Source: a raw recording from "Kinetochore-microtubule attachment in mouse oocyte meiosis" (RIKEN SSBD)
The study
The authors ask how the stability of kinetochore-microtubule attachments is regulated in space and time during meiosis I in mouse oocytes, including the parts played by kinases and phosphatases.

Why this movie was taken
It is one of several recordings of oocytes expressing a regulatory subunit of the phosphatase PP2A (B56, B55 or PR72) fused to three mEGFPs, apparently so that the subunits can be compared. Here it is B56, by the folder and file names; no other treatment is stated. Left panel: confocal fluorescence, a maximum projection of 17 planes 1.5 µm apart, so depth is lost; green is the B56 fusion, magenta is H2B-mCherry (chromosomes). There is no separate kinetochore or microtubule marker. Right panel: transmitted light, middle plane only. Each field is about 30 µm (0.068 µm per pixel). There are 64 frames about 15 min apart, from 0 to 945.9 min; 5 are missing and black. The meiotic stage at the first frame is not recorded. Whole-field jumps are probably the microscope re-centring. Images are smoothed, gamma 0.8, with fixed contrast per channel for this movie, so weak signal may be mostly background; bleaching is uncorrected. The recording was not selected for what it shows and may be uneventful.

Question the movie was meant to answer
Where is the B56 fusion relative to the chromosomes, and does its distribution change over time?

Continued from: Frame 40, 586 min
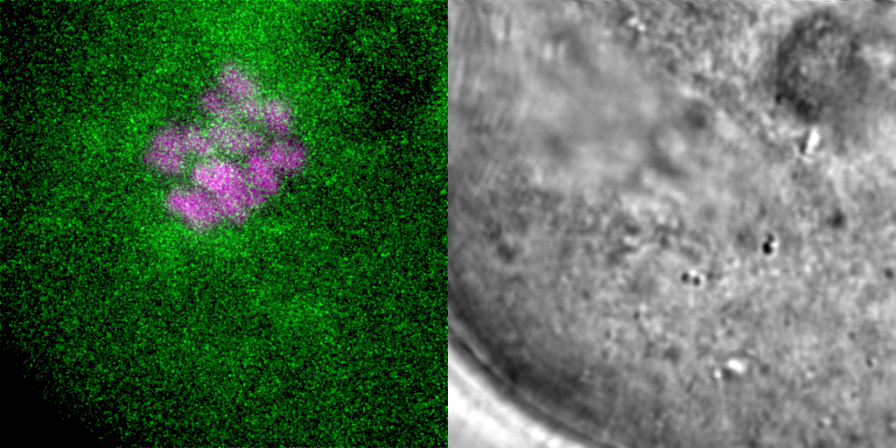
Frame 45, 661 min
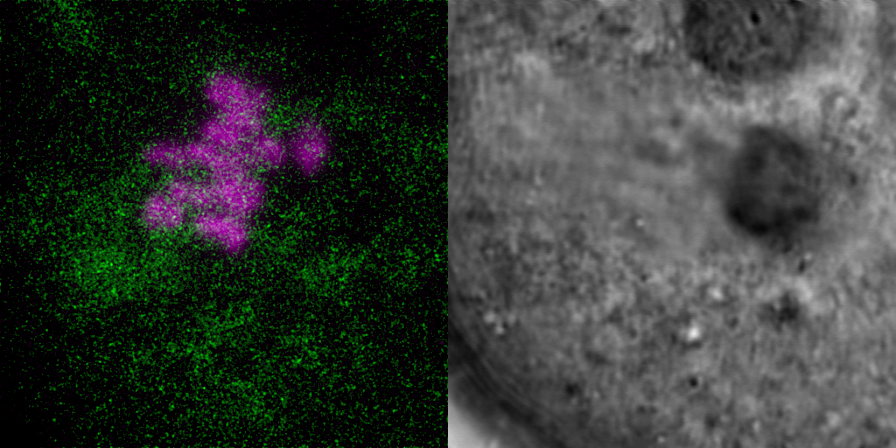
The meiosis II spindle is probably becoming bipolar, and the chromosomes are gathering across its middle. The group loosens to about 12 µm tall by 616 min, then most of it condenses into an irregular column by 646–661 min, about 4–5 µm wide at its narrowest. In transmitted light, a smooth zone with faint streaks runs across the column's long axis, as expected for a plate seen edge-on, although spindle turning could contribute. One chromosome moves out from the cluster edge by 616 min and remains apart; two others stand off at 646 min but touch the column by 661 min, so congression is incomplete.

A dark, granular round body, 6–8 µm across, shifts toward one end of the smooth zone, while a second enters view. They are probably defocused droplets or vacuoles inside the oocyte, like the sphere beside the chromosomes at 0 min.

B56 signal falls markedly after 631 min while H2B-mCherry stays bright, leaving patches in granular cytoplasm. The chromosomes now stand out: in most frames from 601 min their B56 exceeds the dark spindle zone next to them. H2B-mCherry is no brighter than in meiosis I, when chromatin showed no B56 excess, so bleed-through is unlikely. The signal covers the chromatin broadly and forms no paired foci, so it could lie on chromosome arms as well as centromeres.

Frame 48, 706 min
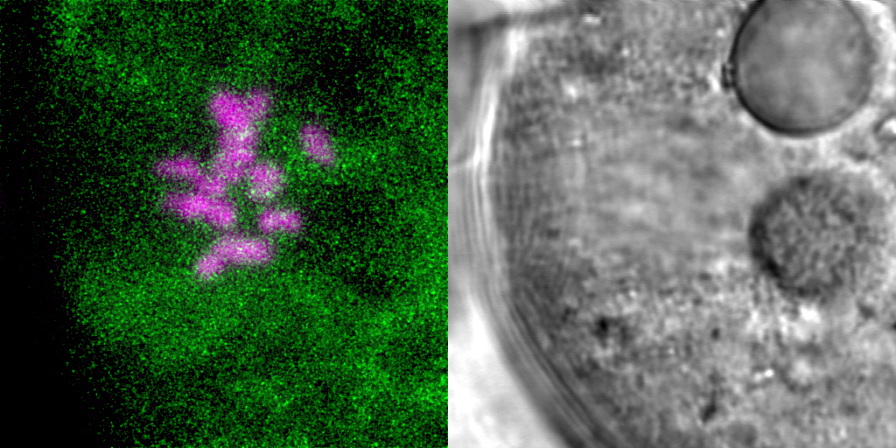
The meiosis II spindle has not held its chromosomes in a stable plate. They form a tighter slanted band, about 8 µm across, at 676 min, then loosen into discrete bodies by 691–706 min. The band's length stays at 12–13 µm, so mainly its order changes. Some dyads are probably still correcting attachments or oscillating about the equator, although spindle turning could also open the band. One chromosome stays apart throughout, so congression remains incomplete. Streaks in the smooth zone still run across the band, roughly toward the cortex, consistent with a persisting bipolar spindle.

The round bodies look increasingly like droplets or vacuoles: one now shows a sharp edge and smooth interior, like the possible injection-oil droplet at 0 min, and the other excludes B56 signal and lacks H2B-mCherry.

B56 signal recovers through the cytoplasm as the optical view changes, so the loss at 661 min was probably partly focus or depth. The spindle zone is again dimmer than cytoplasm, and the chromosomes remain brighter in B56 than that zone, most clearly at 676 min. The excess is spread over the chromatin without paired foci, so B56 is probably on the chromosomes, but where on them is not resolved.

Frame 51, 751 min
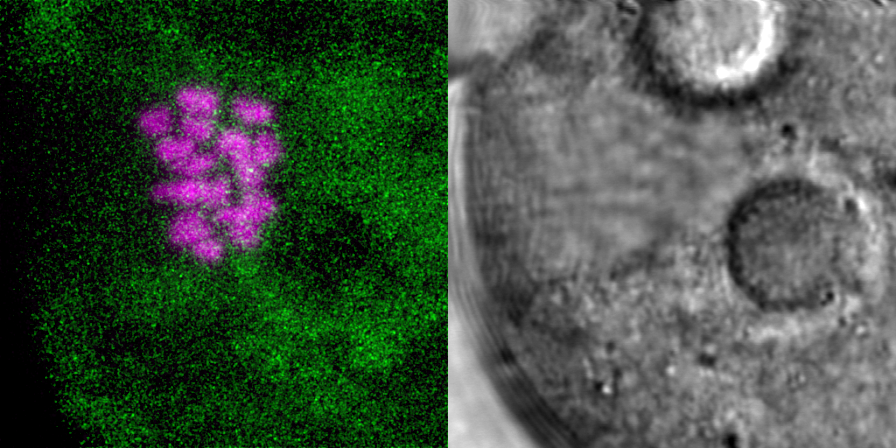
The meiosis II oocyte has drawn its stray chromosome back toward the others, so congression has advanced without yet giving a narrow plate. The body that stood apart at 706 min is probably the one about 1 µm from the group at 751 min. With it included, the group narrows from about 12 to 10 µm, while its length stays near 12–13 µm. By 736 min the thick strands have become rounded, closely spaced bodies, an arrangement largely kept at 751 min.

They form a broad patch with two rough, interconnected columns. A tilted plate would look like this, as would dyads still scattered along the spindle. Sister separation in anaphase II is not supported, since no clear gap divides the columns. Unfertilised mouse oocytes normally arrest at metaphase II.

The smooth zone keeps its faint streaks and stays between cortex and round droplet-like body, consistent with a persisting spindle.

B56 remains brighter in the interior cytoplasm. Over the chromosomes it is nearly level with the spindle zone at 736 min but above it again at 751 min, most on the interior side. No paired foci appear, so weak chromosomal B56 persists without a kinetochore pattern.

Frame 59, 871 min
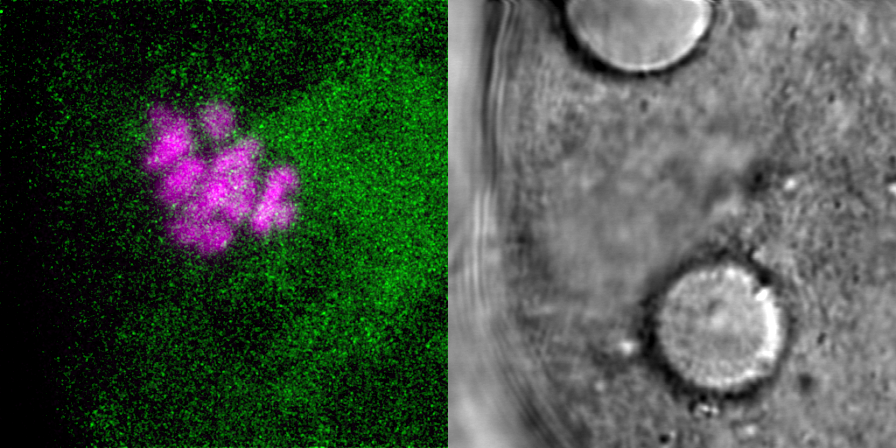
The meiosis II oocyte still holds its chromosomes in one group, but has not settled them into a lasting narrow plate. They tighten to about 8–9 by 12–13 µm by 811 min, then open to about 12 µm in both directions by 826 min, with several dyads standing off at the edge. By 871 min they cluster again, about 10–11 µm each way, with a pair of bodies slightly apart on the interior side. Dyads are probably still correcting or oscillating, although spindle turning could widen a plate by showing it more face-on. No two sets part and the cortex forms no new bulge, so anaphase II is unsupported.

The smooth zone persists beside the cortex, but its streaks fade, leaving the spindle axis uncertain. The round body I used as a landmark now looks smooth and sharp-edged, favouring a droplet whose look changes with focus.

B56 stays on the chromosomes: in every frame from 766 to 871 min it is brighter over them than in the spindle zone beside them, even after allowing for the slope toward the interior cytoplasm. That cytoplasm is still the brightest region, with a sharp border against the dim spindle zone at 871 min. The chromosomal signal is broad, not paired foci, so centromeres, kinetochores and arms cannot be told apart.

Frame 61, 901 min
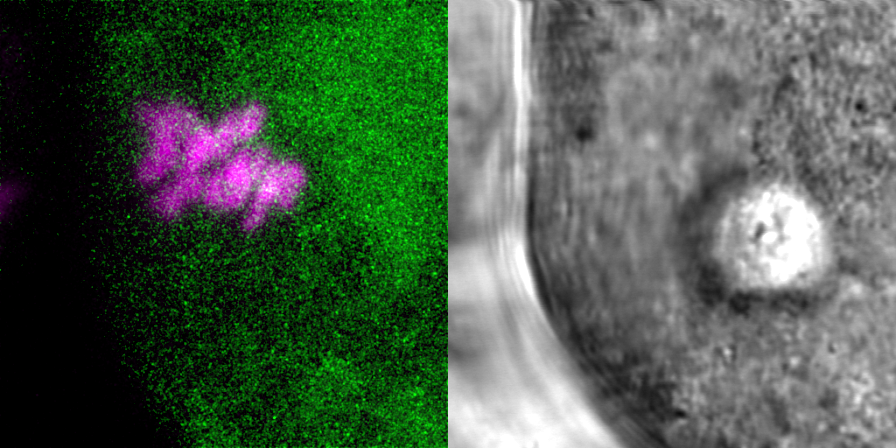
The meiosis II oocyte has probably drawn its dyads into a metaphase-like plate. From about 10–11 µm each way at 871 min, the group becomes a slanted band by 886 min, and at 901 min it measures about 12 by 7 µm. Several chromosomes now appear as parallel rods lying across the band, as expected if sister kinetochores are pulled toward opposite poles, although spindle turning could reveal the same order. The edges remain ragged and earlier bands loosened, so stability is unproven.

The band runs inward from the cortex, implying a spindle lying roughly along the surface, as in other mouse metaphase II oocytes. Faint streaks parallel to the cortex fit, but could partly be edge diffraction. The axis has therefore turned since 706 min.

Faint H2B-mCherry appears beyond the cortex at 901 min, probably polar-body chromatin, supporting that this set stayed in the oocyte.

B56 is strongest in interior cytoplasm but now follows the plate: chromatin is clearly brighter than the spindle zone on both sides, most in the interior half, and B56 varies with H2B-mCherry across the plate more closely than before. It still forms no paired foci. In other mouse eggs PP2A sits at metaphase II kinetochores (PMC8967304), one candidate site for this signal.

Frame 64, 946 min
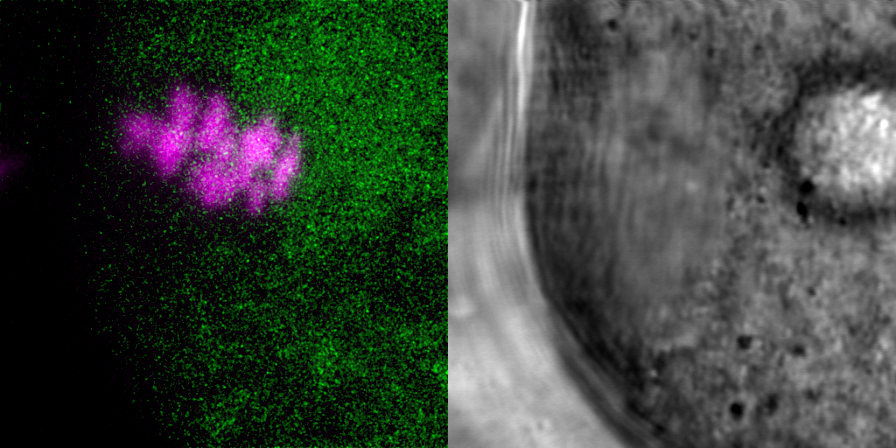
The meiosis II oocyte is holding its dyads in a metaphase-like plate, consistent with the metaphase II arrest normal before fertilisation. The band stays about 11–13 µm long and roughly 7 µm wide from 901 to 946 min, whereas the band of 676 min soon loosened. From 916 min several rods lie side by side across it, most nearly parallel to the cortex. Individual rods still shift and the edges stay ragged, so some dyads probably still oscillate. Neither set separation nor a new cortical bulge appears.

Streaks now run along the smooth zone several micrometres inside the cortex, making diffraction a weaker explanation and supporting a spindle parallel to the surface. Faint H2B-mCherry persists beyond the cortex, strengthening its reading as polar-body chromatin.

B56 remains on the plate while the signal around it fades: by 946 min the spindle zone has dimmed, but chromatin still exceeds it by about as much as at 901 min. Interior cytoplasm is still brightest. Across the recording B56 therefore moved onto the chromosomes twice, weakly before anaphase I and again during meiosis II, with no clear excess at first or around anaphase. The late signal is spread over chromatin rather than in paired foci, so its exact site is unresolved.

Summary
The mouse oocyte divides its chromosomes asymmetrically through two meiotic spindles without an interphase nucleus between them. At 0 min the bivalents lay in an irregular cluster, with envelope breakdown probably under way or recent. They spread apart by 45–75 min, began sharing an orientation at 90–150 min and congressed by about 270 min. The spindle probably turned end-on at 330 min, when roughly 20 bivalents were distinct. At 405 min a cortical bulge and a fall to about 60% of the earlier projected chromatin suggested anaphase I with one set in view, and two separated sets at 435 min confirmed it. The retained set stayed compact at 450–465 min, then opened into separate bodies by 495 min without visible decondensation. Bands formed and loosened from 646 min. From 886–901 min to the end a ragged plate persisted, with rods lying across it near the cortex, as in metaphase II. Microtubules presumably drove these movements, but they were unlabelled and rotation complicated the views.

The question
B56 is mainly cytoplasmic, but its relation to the chromosomes changes with time. Until about 255 min chromatin is no brighter than the spindle zone beside it. An excess appears at 285–315 min and is clear at 330–375 min, when small grains are concentrated on the bivalents; it halves by 390 min and is gone at 405 min. The dyads are darker than their surroundings at 480–495 min, then stand above the spindle zone in most frames from 601 min and throughout 751–946 min. H2B-mCherry does not explain this: it was similar in early meiosis I, and an isolated chromatin body at 541–556 min was bright in H2B but nearly free of B56. Three other B56 oocytes also gain chromosomal B56 late in meiosis II, one of them with clear foci, many paired, on bivalents before anaphase I; a B55 oocyte shows neither. Centromeres and kinetochores are the likely sites in meiosis I. The broad meiosis II signal cannot be placed without a kinetochore marker.

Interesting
1. B56 appears to load onto chromosomes late in meiosis I, after congression, then drop at anaphase. I am moderately confident: the signal is weak here, but another oocyte shows it plainly. Rising phosphatase could let attachments stabilise, though this movie cannot test that. A kinetochore marker, 3D quantification and B56 mutants unable to bind BubR1 or shugoshin would.

2. The spindle region is dimmer than cytoplasm here, with a sharp border at 871 and 946 min, whereas in three other B56 oocytes and one B55 oocyte the area around the meiosis I chromosomes is usually brighter than more distant cytoplasm. The dim zone is therefore probably not a general property of B56; autofluorescent organelles showing through low expression are a likely cause. Uninjected oocytes with mitochondrial and ER dyes would test it.

3. Meiosis II chromosomes took about 400 min from individualising (495 min) to a lasting plate, against 70 ± 20 min for congression in other mouse oocytes (PMC6680117). Slow attachment correction, excess B56 or phototoxicity could cause this, and rotation could exaggerate it. My confidence is low to moderate. Comparing 3D plate width in uninjected, low-expression and B56-mutant oocytes would help.

